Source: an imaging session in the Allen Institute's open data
# Running turns up deep visual cortex, and the eye helps decide which cells answer

Two excitatory neurons, 64 µm apart in the primary visual cortex of one mouse, preferred the same photograph. When the mouse ran, one responded five times more strongly and the other nearly fell silent. They looked like two cell types with opposite instructions from the motor system. But this mouse held its eye in a different position when it ran. When the eye took that position at rest, the two cells traded places in much the same way.

Running therefore seems to do two things to this circuit. It roughly doubles visual responses, and it moves the picture on the retina, which changes which cells have something to respond to. The same session shows a cortex that goes on marking picture changes after the mouse has almost stopped reacting to them, a small group of cells that fire in the gaps between pictures, and slow waves at rest that coincide with weaker responses.

## The circuit and the experiment

The cells lay 375 µm below the surface. That is near the border between layer 4, the main recipient of input from the visual thalamus, and layer 5, which sends cortical output to the rest of the brain. The population may include both. Excitatory neurons carried the calcium indicator GCaMP6f, which brightens when a cell fires, and 186 were imaged 31 times a second for 75 minutes. Responses are given as percentage brightening, after discounting the glow of the surrounding axons and dendrites, called the neuropil. "Firing" means activity inferred from the calcium signal.

The mouse, a female nearly five months old, was head-fixed on a running disc. She had been trained to lick for water when a repeating picture changed. On this day the spout was withdrawn, for the third time in a session of this kind. The eight photographs were not her training set, but she had seen them in eight earlier sessions, so they were no longer new.

For an hour, a picture flashed for 250 ms every 750 ms, with grey in between. It changed identity 357 times, and 186 flashes were omitted. Five minutes of grey came before and after, and ten repeats of a 30-second film closed the session. The mouse ran through 32% of the flashes, typically at 30 cm/s, and rested through 66%. Running bouts recurred to the end, which helps separate the effects of behaviour from those of time.

## A few cells carry the pictures, but most cells can see

Seventy-three cells (39%) brightened reliably, by at least 3%, to one or more pictures; a 2% threshold would admit about a hundred. Of the 73, 44 answered only one of the eight. The typical response reached half its height 120 ms after the picture appeared. Activity was very unequal: ten cells supplied 40% of the summed response, and the strongest alone supplied 16%. One of the most selective cells answered 99% of the flashes of its picture, brightening by 66% on average, and gave less than 1% to each of the other seven.

The remaining cells were mostly not blind. The film reliably drove 118 cells (63%), and a cell's response to the pictures said nothing about its response to the film (rank correlation −0.05). The film recruited 62% of the picture-driven cells and 65% of the others. The cell that dominated the picture hour fired at less than 1% of that rate during the film. Together the two stimuli drove 78% of the population.

The likely explanation is that each cell needs a particular pattern in its receptive field, the small patch of the scene that it monitors. Eight still pictures offer few chances of a match, and a moving scene offers different ones. Silence during the pictures thus says as much about the pictures as about the cell.

## Running doubles the response within a second

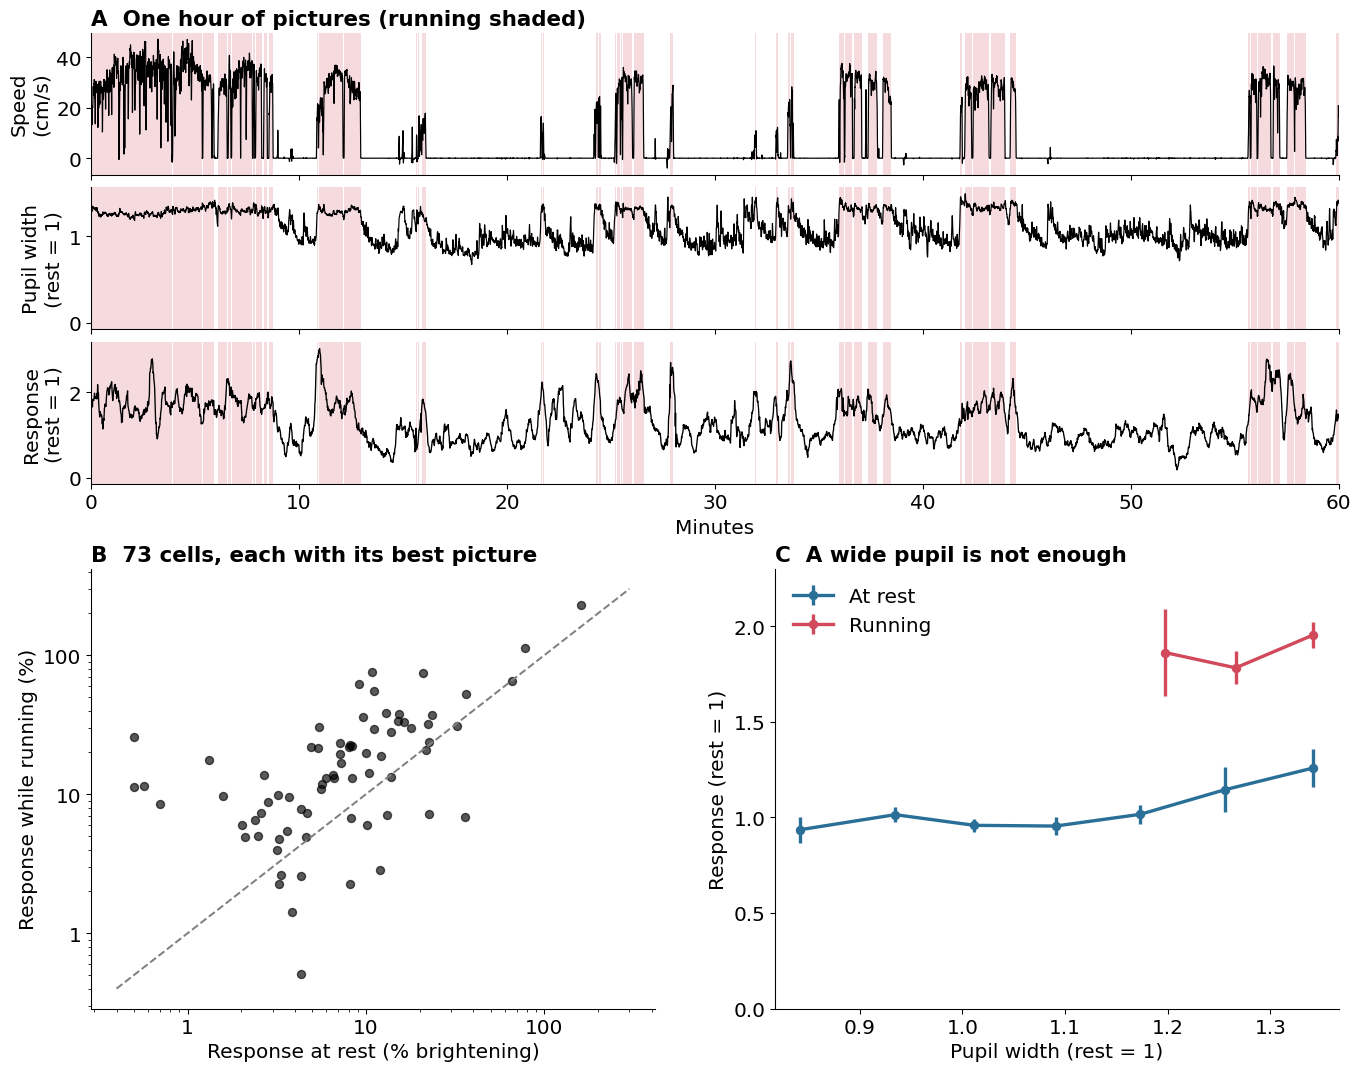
The median picture-driven cell responded 2.0 times more strongly to its best picture during running than at rest (panels A and B). Fifty of the 73 cells were reliably enhanced and eight were reliably suppressed. The factor was also 2.0 in the second half of the hour alone, so it was not a product of early freshness or a fading signal.

The effect behaved like a switch. Slow running was at least as effective as fast running, with factors of 2.4 below 20 cm/s and 1.8 above 32 cm/s. Across 16 starts, responses rose from 1.1 to 2.4 times the resting level within the first second, and the pupil widened with them. Across 14 stops, they fell from 2.2 to 1.4 within a second and a half, while the pupil had barely begun to narrow. Three to six seconds after a stop, responses were most of the way back to normal and the pupil was still 21% wider than usual.

Pupil width, the usual sign of arousal, accounted for only part of the gain (panel C). At rest, responses to the best picture were flat over most of the pupil's range and rose by about a quarter at the widest. With the pupil equally wide in both states, running still multiplied the median response by 1.6.

The extra activity depended largely on visual input. Running raised total firing 2.2-fold during the pictures and 2.1-fold during the film, but only 1.4-fold on the final grey screen. On the opening grey screen, which included little rest, firing was lower during running. Running also made the pictures easier to tell apart. The population's response to a single flash, held out from fitting, identified the picture 99.6% of the time during running and 91% at rest, against a chance level of 12.5%.

Better coding during running is well established (Nature Communications 2022, PMC8967903). Its source is probably mixed. Running already enhances responses in the visual thalamus (Nature Communications 2018, PMC6242985), and it shifts the balance among cortical inhibitory cells in ways that depend on the stimulus (Dipoppa and colleagues, Neuron 2018). This session cannot choose between those routes. The gain followed movement more closely than it followed the pupil, but the pupil is a sluggish gauge, so a fast change in arousal could also carry it.

## Eye position predicts which cells running helps or hurts

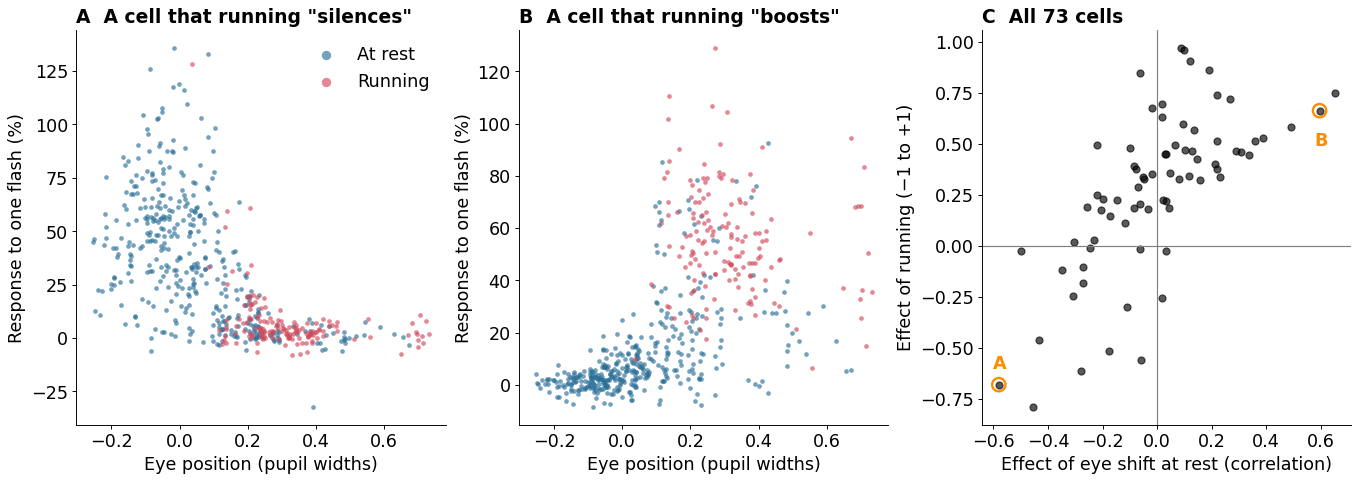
During running, the eye sat to one side of its resting position by roughly a third of the resting pupil's width. It also visited about that position during 14% of resting flashes. Those moments show what the eye shift does without the running.

The first cell of the opening pair brightened by 50% at rest with the eye in its usual place (panel A). With the eye shifted and the mouse still at rest, it gave 6%. During running it gave 7%, so eye position was enough to explain its silence. Its neighbour gave 3%, 25% and 55% in the same three conditions (panel B). For that cell, the shift uncovered a response and running then doubled it.

The pair are extreme examples of a general pattern. Eye position at rest reliably affected 35 of the 73 cells, with the shift helping 15 and hurting 20. A cell's sensitivity to eye position, measured only at rest, predicted how running would affect it, with a rank correlation of 0.72 (panel C). None of 500 time-shifted copies of the eye record did as well. Sensitivity to pupil width predicted almost nothing. The eight cells that running suppressed lost a median of 68% of their response to the eye shift alone.

The shift did not explain the overall gain. With eye position roughly matched between states, running still multiplied the median response by 1.9. It could, however, account for the suppression. When the pupil's position was closely matched, the suppressed cells responded about as strongly during running as at rest, or more strongly.

Brain movement is a serious rival, because it could have carried cells out of focus. The tissue slid about 5 µm during running, and about 1 µm when the eye shifted at rest; movement in depth was not measured. Taken alone, tissue displacement predicted the running effect as well as eye position did. When each was adjusted for the other, however, eye position kept most of its predictive power (0.66) and displacement lost more than half of its own. The effect could also depend on the picture. With the eye shifted at rest, one cell's response to one photograph fell from 13% to 1%, while its response to another rose from 5% to 17%. A change of focus would have affected both alike.

The probable mechanism is simple. A small rotation of the eye slides an edge or a patch of texture into one cell's receptive field and out of another's. Receptive fields were not mapped here, so this is an inference, and a direct eye-position signal to the cortex remains possible. Some studies guard against the problem by discarding trials with shifted gaze (Dipoppa and colleagues, 2018). Here it mattered a great deal: much of what looked like diversity in motor modulation followed where the eye pointed.

## The cortex keeps marking changes after the mouse's reaction fades

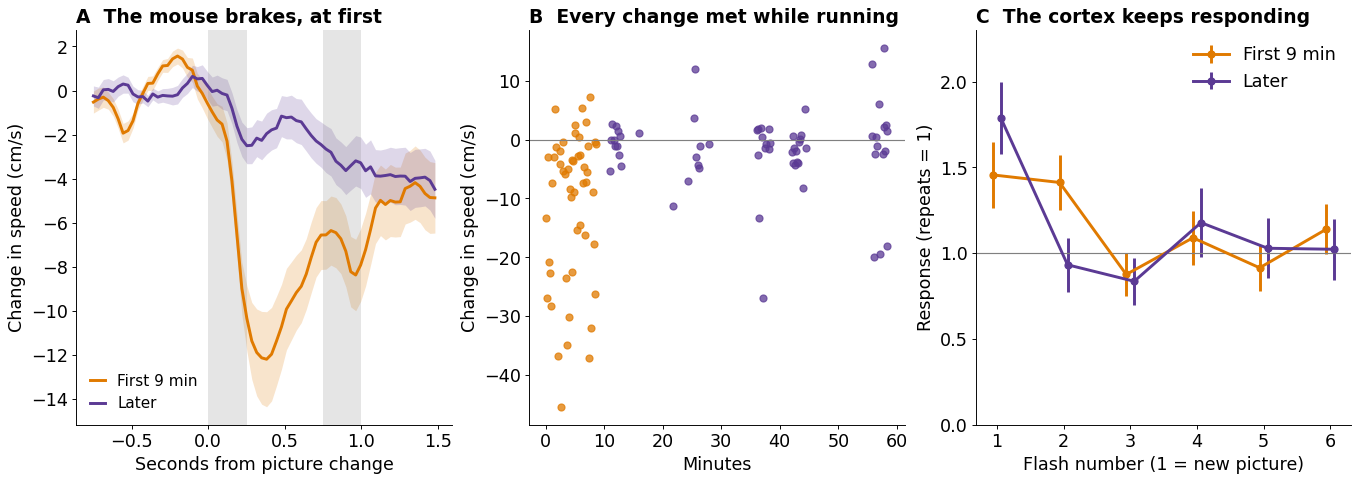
Although there was nothing to lick, the mouse at first braked when the picture changed. Slowing began within about 200 ms (panel A). During the first nine minutes, which she spent in nearly continuous running, 50 changes cost her an average of 11 cm/s, while repeated pictures cost almost nothing. Mice performing the rewarded task also slow after a change (eLife 2020, PMC7043888), so this was plausibly a remnant of the trained response.

After her first long rest, the braking largely disappeared (panel B), leaving only a small, brief dip. Over 62 later changes met while running, she slowed by 1.8 cm/s on average, not reliably more than the 1.0 cm/s after repeats.

The cortical signal did not fade with it (panel C). During running, a new picture drew 1.5 times the population response of its later repeats in the first nine minutes, and 1.8 times afterwards. The two values are not clearly different. Whatever reduced the braking, it did not do so by erasing the change response of these cells. A reasonable guess is that circuits further downstream stopped acting on a signal that no longer brought water, although habituation or fatigue would look the same.

The change response itself resembles recovery from adaptation. Most of the excess was gone by the third flash. A single omitted flash, which gave the circuit a longer pause, raised firing to the next, unchanged picture about 1.5-fold, close to the 1.6-fold rise for a real change. The two matched at rest, but during running a real change did more (1.8-fold against 1.4-fold). Synapses that tire with use and recover over a second or so could produce both effects without any comparison against an expectation. Not every cell fitted this account. Eighteen reliably preferred the first flash of their picture, but six responded reliably more once it had repeated.

## Some cells fire in the gaps

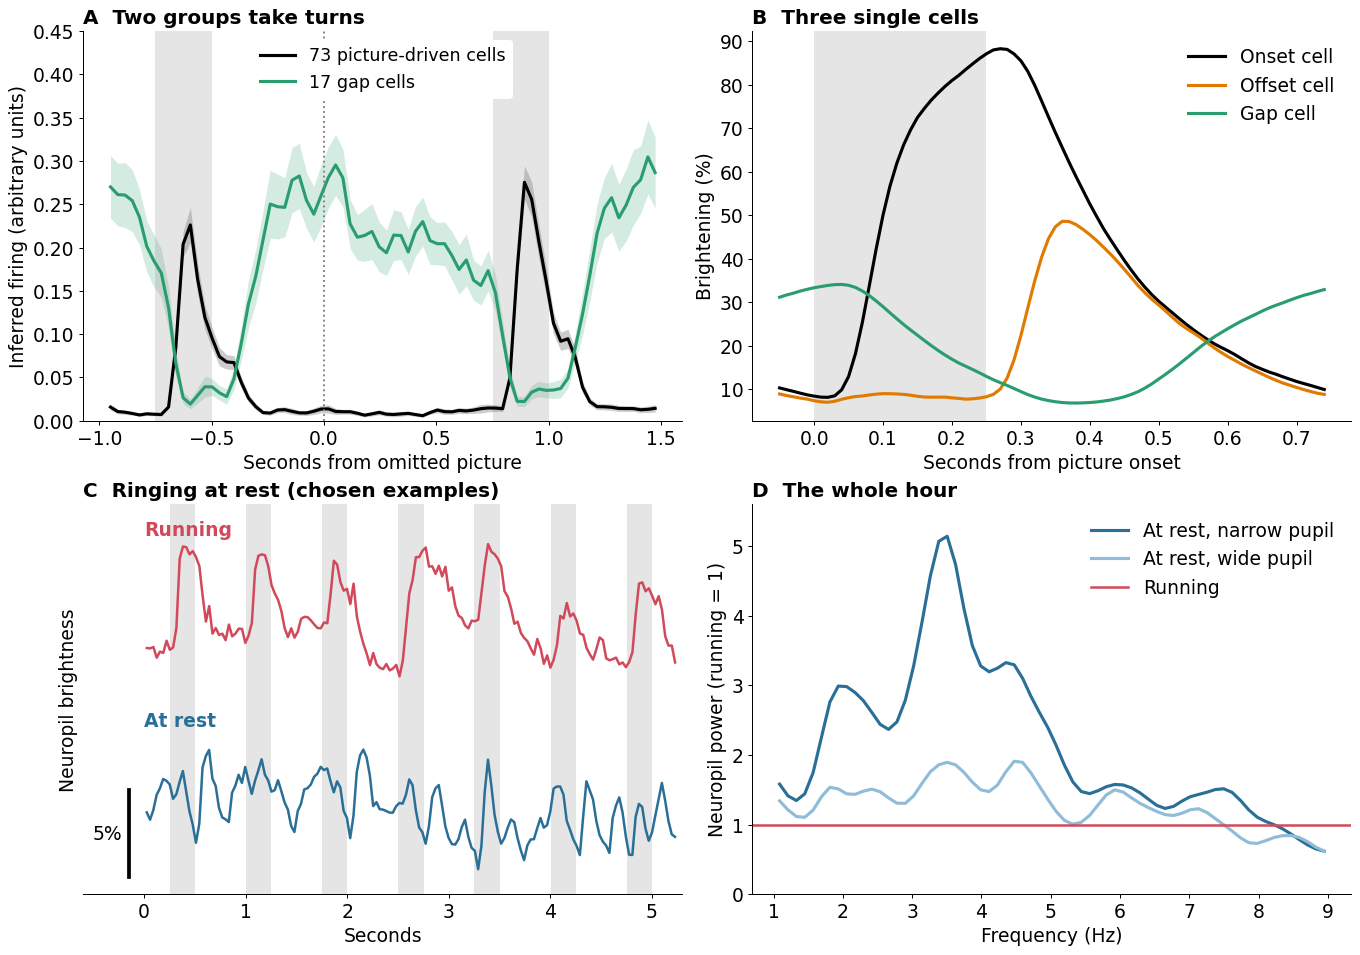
About 17 cells (9%) were suppressed by all or nearly all of the pictures, and they fired during the grey intervals instead. Each flash cut their combined firing by 89%. They and the picture-driven cells therefore took turns (panel A, where grey bars mark pictures). Although almost any picture silenced them, most still registered which one it had been. The typical gap cell fired about twice as much after its most effective picture as after its least effective.

When a flash was omitted, the gap cells simply carried on. Their combined firing showed no step at the moment the picture was due, and it sagged slightly over the long gap, with some cells fading and others climbing. The picture-driven cells stayed quiet. About ten cells in the field brightened gradually through omissions. Several were gap cells and none was picture-driven, which suggests release from suppression more than surprise. Electrical recordings in this task likewise found ramps in visual cortex, but no response locked to the missing picture (Science Advances 2025, PMC12094227).

Gap cells did not need the beat of the flashes. The median gap cell was as active during the five-minute grey periods as over the picture hour, whereas the median picture-driven cell fell to about a sixth. Two gap cells stood out. One fired five times more in both grey periods than during the pictures, and far less during the film, as if it reported an empty screen. Another fired nine times more during running than at rest, yet the pictures still interrupted it. One guess is that a steady excitatory drive, topped up when certain pictures vanish, is cut off by inhibitory neurons that pool the activity of many differently tuned neighbours. Those inhibitory cells were not recorded.

The end of a picture was also an event in its own right. Fourteen cells, five of them gap cells, brightened just after at least one picture vanished. The cleanest offset cell did nothing while its preferred picture was on, then reached half its peak about 60 ms after the picture disappeared (panel B). Its speed and its preference for one picture suggest a visual response to the local change in light as the screen returned to grey.

## At rest the tissue rings, and responses briefly weaken

During running, the neuropil typically gave one pulse per flash. At rest it often broke into waves at 3–5 cycles per second (panel C of the last figure). Power in that band, beyond the average response to the pictures, was 2.8 times the running level. It was 1.7 times that level when the resting pupil was wide and 3.9 times when it was narrow. The excess was broad, unlike that of a sharply tuned oscillation, and greatest near 3.5 Hz (panel D). Opposite sides of the imaged field rose and fell together during strong episodes (correlation 0.89).

Power in this band at rest fell by about 40% when a flash was omitted, and it was about 60% lower on the final grey screen than during the pictures. Some of it may simply be variation in the visual response, since it fell on grey during running too. The resting excess did not need the flashes, however: on that grey screen, rest still had more than three times the power of running. Tissue movement is an unlikely cause, since the brain was steadiest when the rhythm was strongest. A separate, constant 2.5 Hz ripple, apparently from the instrument, was removed and does not account for it.

Ringing went with weaker responses, but only briefly. Among resting flashes with a fairly narrow pupil, those preceded by strong ringing in the last half second drew responses about 17% smaller, and the reduction held for all eight pictures. The population identified the picture on 84% of those flashes, compared with 89% otherwise. Ringing a second earlier predicted nothing. The rhythm itself was faint in the cell bodies, so it may reside mostly in incoming axons and in dendrites, or in firing too sparse to detect.

Electrodes have shown a 3–6 Hz rhythm in the visual cortex of immobile mice that is strongest in layer 4 and has been proposed as a counterpart of the primate alpha rhythm (Neuron 2019, PMC6367010). The waves here may be the same phenomenon. A plausible guess is that the loop between thalamus and cortex rings readily when arousal is low, and that a picture arriving during the waves meets a less responsive circuit. The session shows the association, not its cause.

## What this adds up to

In this patch of cortex, the answer to a given photograph varied with at least four things besides the photograph: whether the mouse was running, where her eye pointed, how recently the same picture had appeared, and whether the tissue was ringing at that moment. Picture identity survived all of this well. A readout fitted only to resting responses still named the picture on 99% of running flashes, although the reverse transfer reached only 79%.

These are measurements from one plane in one mouse on one day. The running gain, the adaptation and the slow rhythm agree with other work. The size of the eye-position effect and the fading of the braking response belong to this session, and may depend on this animal's habits and on these eight pictures.

